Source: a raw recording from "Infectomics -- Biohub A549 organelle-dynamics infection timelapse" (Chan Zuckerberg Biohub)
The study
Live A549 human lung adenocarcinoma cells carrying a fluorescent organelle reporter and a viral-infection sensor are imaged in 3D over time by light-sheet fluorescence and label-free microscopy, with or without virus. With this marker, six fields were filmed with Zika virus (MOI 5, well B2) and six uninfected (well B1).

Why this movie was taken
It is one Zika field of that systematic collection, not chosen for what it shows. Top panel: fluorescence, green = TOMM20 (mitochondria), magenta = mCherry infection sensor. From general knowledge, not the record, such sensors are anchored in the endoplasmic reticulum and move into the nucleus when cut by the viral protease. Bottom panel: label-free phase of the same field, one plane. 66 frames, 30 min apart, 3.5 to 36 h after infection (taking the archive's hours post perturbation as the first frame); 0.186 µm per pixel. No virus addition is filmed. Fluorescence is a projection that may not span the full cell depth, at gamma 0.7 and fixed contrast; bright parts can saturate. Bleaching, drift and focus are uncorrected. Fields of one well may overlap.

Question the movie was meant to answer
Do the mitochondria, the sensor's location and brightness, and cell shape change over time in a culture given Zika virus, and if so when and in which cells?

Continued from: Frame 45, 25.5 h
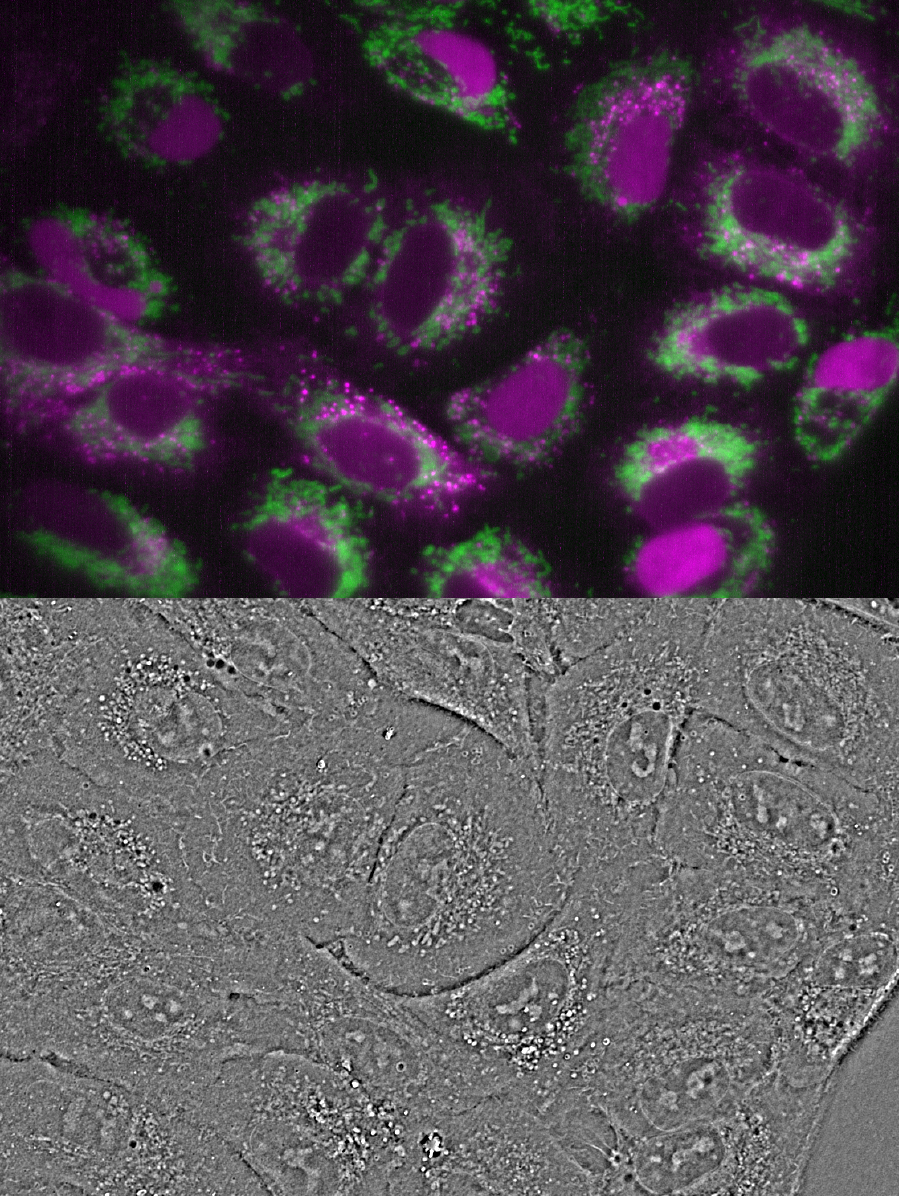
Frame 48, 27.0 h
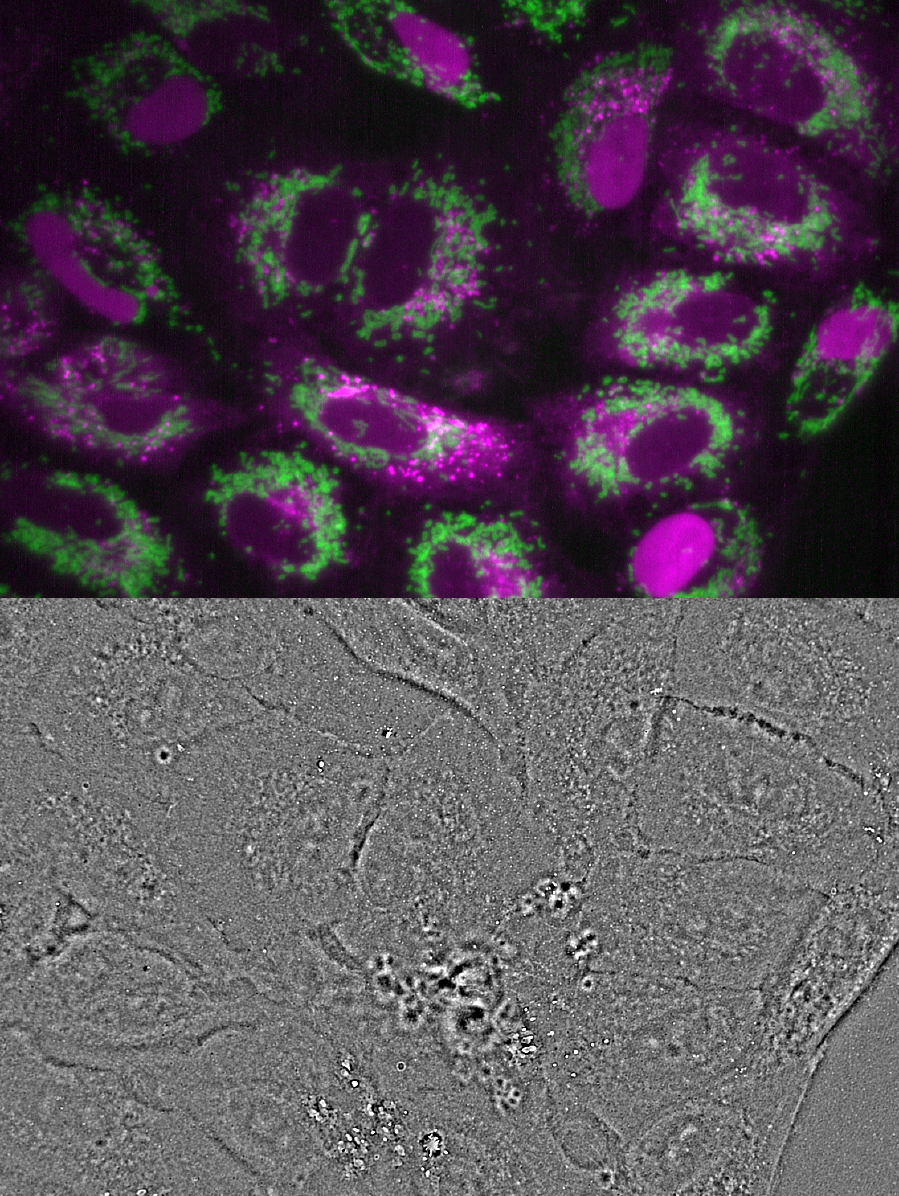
The wedge cell dies, the first clear death in this field. At 25.5 h it is still attached, with an mCherry-filled nucleus ringed by mitochondria. By 26.0 h it is a heavily blebbed mass in phase with separate fragments nearby, and its nuclear mCherry and TOMM20 network are almost gone. The debris persists and scatters through 27.0 h, which excludes mitosis. Blebbing and fragmentation suggest apoptosis, and rapid mCherry loss suggests membrane rupture, although a body lifted above the imaged depth would also lose signal. Its nucleus had doubled in mCherry before death, in step with its sister above, so sensor cleavage followed by death is a reasonable reading, though nothing here identifies the cause.

Neighbours seem to fill the space: the puncta-rich cell extends its puncta-laden end toward it, and diffuse mCherry in the hub cell spreads that way. The hub cell's nucleus leaves its border with the lower-centre cell as mitochondria encircle it, so that placement was temporary. So was the thinner border between the upper-right daughters, which is dark again by 26.5 h.

The lower-centre cell, still brightest, survives with its network, as do the edge cell and the wedge's sister. The level of nuclear mCherry therefore did not predict which of these cells died first.

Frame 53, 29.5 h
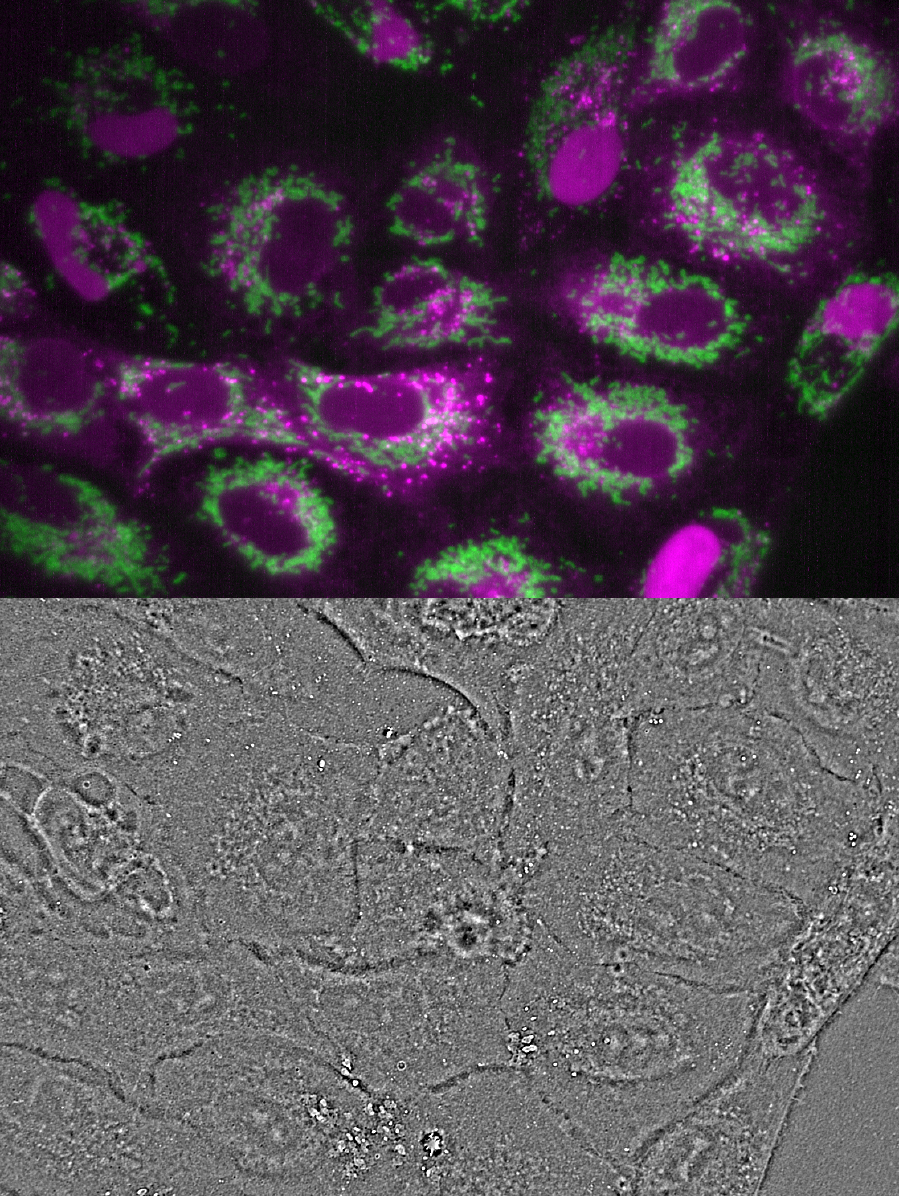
Cell division continues at 29.5 h, but so do signs of stress. The upper of the upper-right daughters, itself born near 7 h, rounds at 27.5 h with retraction fibres anchoring it, then splits by 28.0 h: a cycle of about 21 h. The right central cell, a member of the original compact pair, is flat at 28.5 h, rounded with short mitochondria and a cleared centre at 29.0 h, and two daughters by 29.5 h, already with tubules. Both dividing lineages have stayed dim, and all four new nuclei refill only to dim mCherry.

The dead wedge cell's fragments gather and dwindle; neighbours may engulf them, or they may detach.

The far-left cell with the bent, bright nucleus gains thick, lobed margins from 28.0-28.5 h, probably retracting or blebbing, while its TOMM20 network persists. Another cell at the top edge pulls into a thick, beaded body from 28.5 h, mostly out of view.

Nuclear mCherry climbs again in two cells. The lower-centre nucleus gains about a quarter from 26.5 to 28.5 h and begins to saturate, so its true level may be higher. The wedge's surviving sister also brightens by about a quarter, but its nucleus becomes smaller, so much of that late gain may be concentration. Sensor cleavage remains the best explanation for the longer trend, since dim neighbours stay level.

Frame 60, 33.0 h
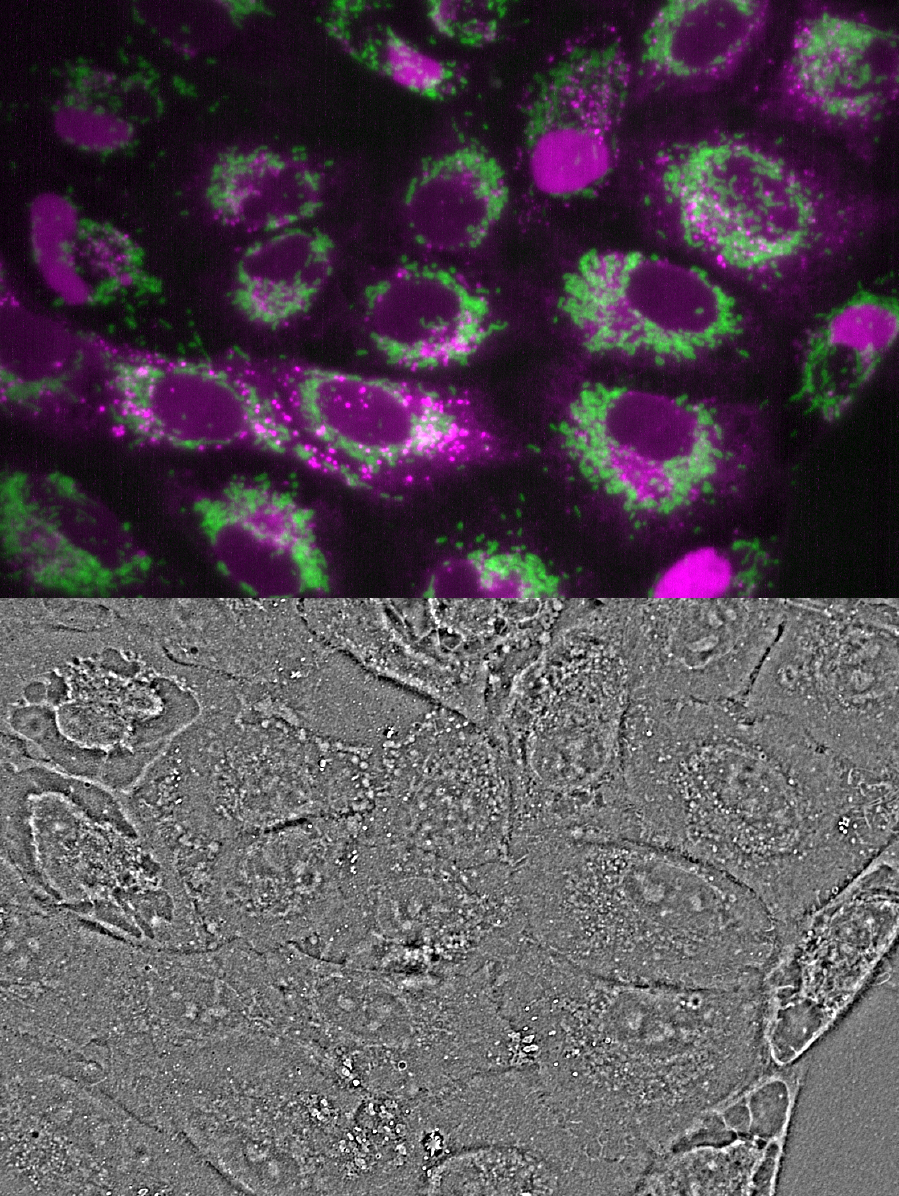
The culture is separating into two behaviours, and this is the best evidence of infection so far. Cells with bright mCherry nuclei are changing shape: the upper-left one retracts into a lobed, thick-margined body from 30.5-31.5 h, and the far-left one stays lobed. By 31.5 h the edge cell has sharp, refractile margins, and the lower-centre cell develops large clear lobes, either blebs or vacuoles. Their nuclei brightened hours before these changes, so cell thickening alone does not explain the signal. Protease release of mCherry followed by cytopathic change fits well. The affected cells also come in pairs: the upper-left and far-left cells are sisters from the 14 h division, and the lower-centre and edge cells formed the original lower-right pair.

In other work, Zika induces ER-derived vacuoles [PMC6971992], and in A549 cells its replication vesicles cluster at the microtubule-organizing centre on one side of the nucleus [PMC13288479]. The far-left nucleus, bent since about 19-20 h with mitochondria in its hollow, may be related.

Dim-nucleus cells behave normally. The left central cell, the other member of the compact pair, is flat at 31.5 h, round with radial retraction fibres at 32.0 h, and two daughters by 32.5 h, rebuilding perinuclear networks by 33.0 h. TOMM20 looks sparser and shorter in the upper-left retracting cell, while dim-nucleus neighbours keep dense networks.

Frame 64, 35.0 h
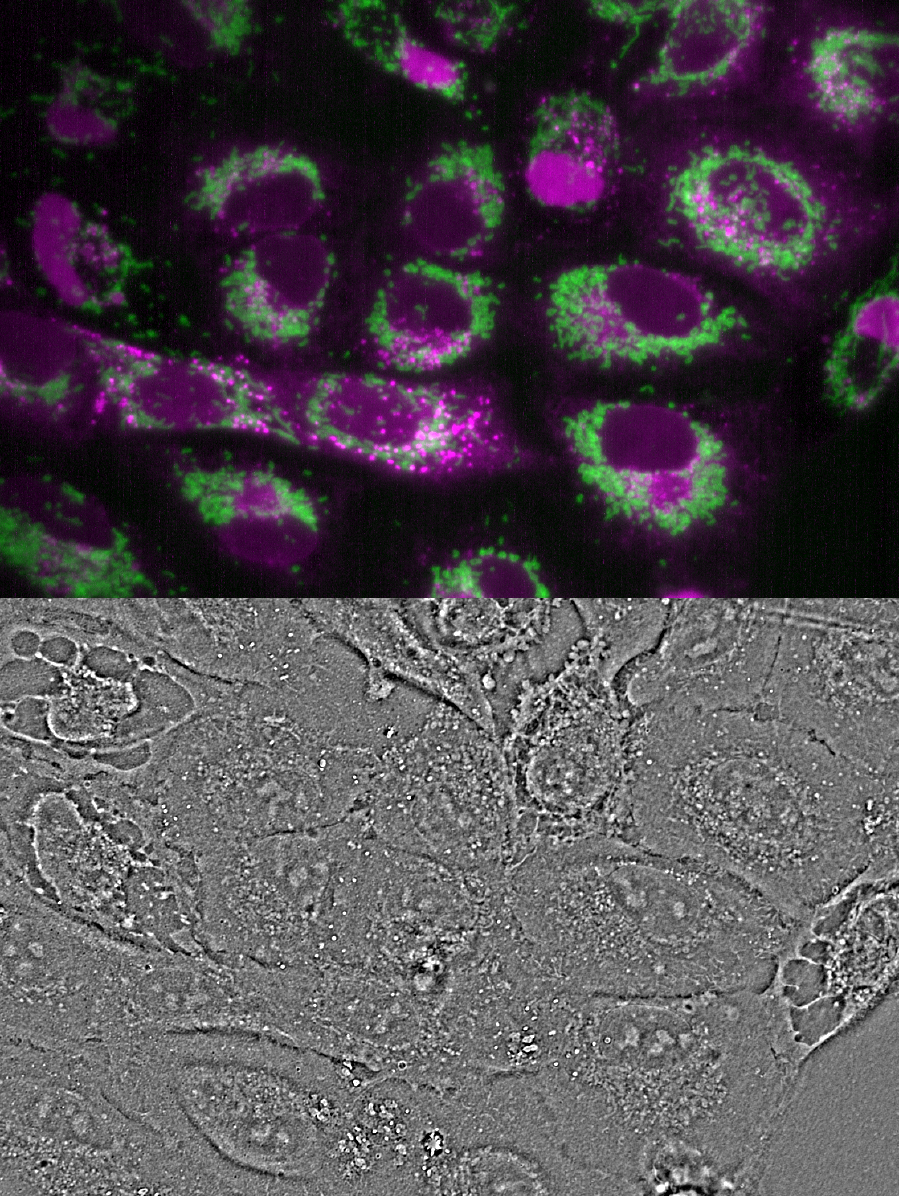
The bright-nucleus cells are failing one after another, strengthening the link between high nuclear mCherry and cytopathic change. The lower-centre cell keeps its bright nucleus and clear lobes through 34.5 h, then within the next half hour pulls back, its nuclear mCherry disappears from view and a dark, beaded mass remains at the field edge by 35.0 h. This fits collapse or death, but most of the cell is out of view. The upper bright-nucleus cell, fairly flat at 33.0 h, progressively retracts behind a thick, beaded margin as its nucleus shrinks. The upper-left and edge cells enlarge clear, rounded compartments around granular centres, more like vacuoles than transient blebs. In other work, Zika causes ER-derived, paraptosis-like vacuolation [PMC6971992], a plausible cause here but unproven.

Dim-nucleus neighbours mostly stay spread with dense TOMM20 networks. The newest daughters' nuclei enlarge and face each other with mitochondria on their outer sides, the usual post-mitotic layout. One dim cell below the puncta-rich pair gains a sharp oval border by 35.0 h, perhaps just thickening. No division is visible.

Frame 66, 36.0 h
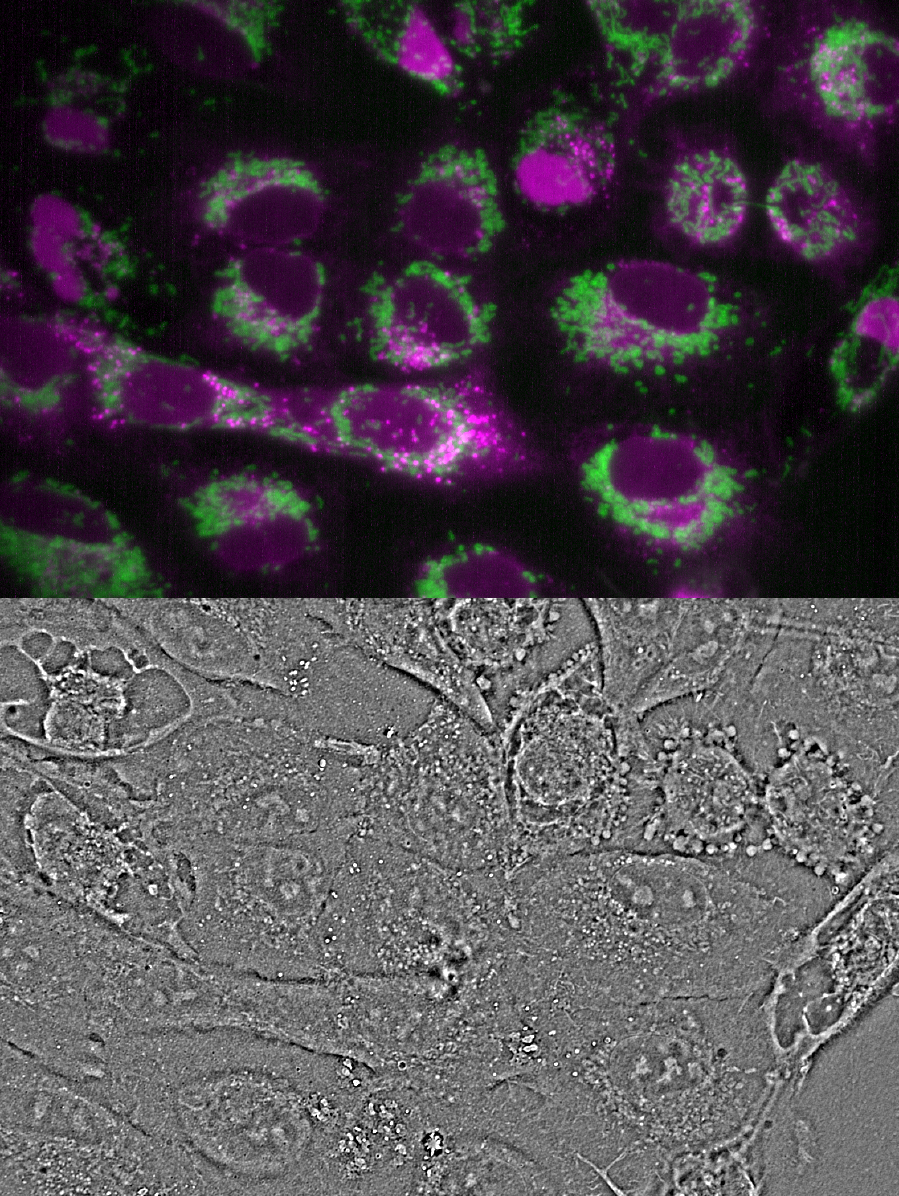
One dim-nucleus cell still divides as the bright-nucleus cells deteriorate, so the two behaviours persist to 36 h. The large upper-right cell is flat at 35.0 h. By 35.5 h it has retracted to a smooth oval on radial retraction fibres, with TOMM20 in short pieces and no mCherry-filled nucleus. By 36.0 h it is two round, blebbing daughters joined by a fine TOMM20 thread, probably a mitochondrion caught in the intercellular bridge. It is the lower daughter of the 7 h division, so its cycle took about 29 h against its sister's 21 h.

The upper bright-nucleus cell rounds further within a sharper circular border, keeping its mCherry. Clear compartments in the upper-left and edge cells become fewer and larger, suggesting fusion of vacuoles. The lower-centre cell remains a beaded mass with thin attachments, so its death remains unproven.

The dim cell's oval border softens, favouring temporary thickening. Across the movie, nuclear mCherry brightening preceded most cytopathic change, while mitochondrial networks persisted but grew sparser in several bright cells. Two uninfected fields show neither strongly mCherry-filled nuclei nor vacuolated cells, and another Zika field shows both, so Zika-driven sensor cleavage is the likely cause, without direct proof of viral protein in these cells.

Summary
These A549 cells migrate, divide and reposition their organelles while a subset deteriorates in the Zika-exposed culture. TOMM20 shows tubular mitochondria around interphase nuclei; at mitosis they break into short pieces, nuclear mCherry disperses, and both layouts return in the daughters. Divisions occur from about 6.5 to 36 h, always in cells whose nuclei were dim at the time.

Nuclear mCherry starts to rise in the lower-centre cell at about 10.5 h and in the edge cell at about 11 h, in the far-left and upper-left cells by 18.5 h, and in the wedge cell and its upper sister by 20-22 h. A top cell is already bright when its nucleus comes into view at 18.5 h. The lower-centre signal grows more than fivefold by 30 h, while dim neighbours stay level. If the sensor works as expected, viral protease frees this mCherry. The wedge cell fragments at 26 h, and from about 28 h the other bright-nucleus cells become lobed, retract or fill with clear compartments.

The refractile granules are not part of the culture: they keep exactly the same place in uninfected fields, so they lie in the imaging path.

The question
Largely yes. Nuclear mCherry rises in single cells from about 10.5 h, and the affected cells change shape or die hours later, between 26 and 36 h, while many neighbours stay dim and spread. Some later brightening is concentration as nuclei shrink, but the edge cell at 11-13.5 h and the upper cell at 20-24 h brighten without shrinking.

Mitochondria change less clearly. Dim cells keep dense networks apart from mitosis. In the upper bright-nucleus cell, TOMM20 around the nucleus falls by about half from 18.5 to 24 h, against about a quarter in two dim cells; flattening, focus and bleaching could contribute.

Two uninfected fields show neither strongly mCherry-filled nuclei nor vacuolated cells, and another Zika field shows both. Sensor cleavage followed by cytopathic change is therefore the best reading. The comparison rests on one well each, and no viral protein was stained.

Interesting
1. Sisters share their fate. Lower-centre and edge (probable sisters), far-left and upper-left, and wedge and upper cells all brighten in pairs, while at least four other pairs stay dim in both members. The mother may have been infected before dividing, or sisters may inherit similar permissiveness or sensor expression. Three pairs are few; tracking many lineages with staining for viral antigen would test this.

2. Large clear compartments fill the upper-left and edge cells by 35-36 h, becoming fewer and larger. They could be fusing, ER-derived vacuoles, as reported for Zika [PMC6971992]. The swelling is clear, its origin uncertain. An ER-membrane marker, a fluid-phase dye and electron microscopy would separate ER vacuoles from blebs or endosomes.

3. No cell divides after its nucleus has brightened. Two bright pairs came from dim mothers that divided at 11.5 and 14 h. Dim cells timed through a full cycle took 21 and 29 h, so 22-25 h without division in these pairs means little; more than 30 h in the lower-centre and edge cells is more suggestive of arrest. A cell-cycle reporter would settle it.

4. The far-left nucleus bends from about 19 h around a mitochondria-filled hollow. Zika replication vesicles cluster at the microtubule-organizing centre in A549 cells [PMC13288479], but an ordinary organelle hub indented a dim nucleus at 22 h. Confidence is low; staining NS3, centrosomes and lamin would test it.

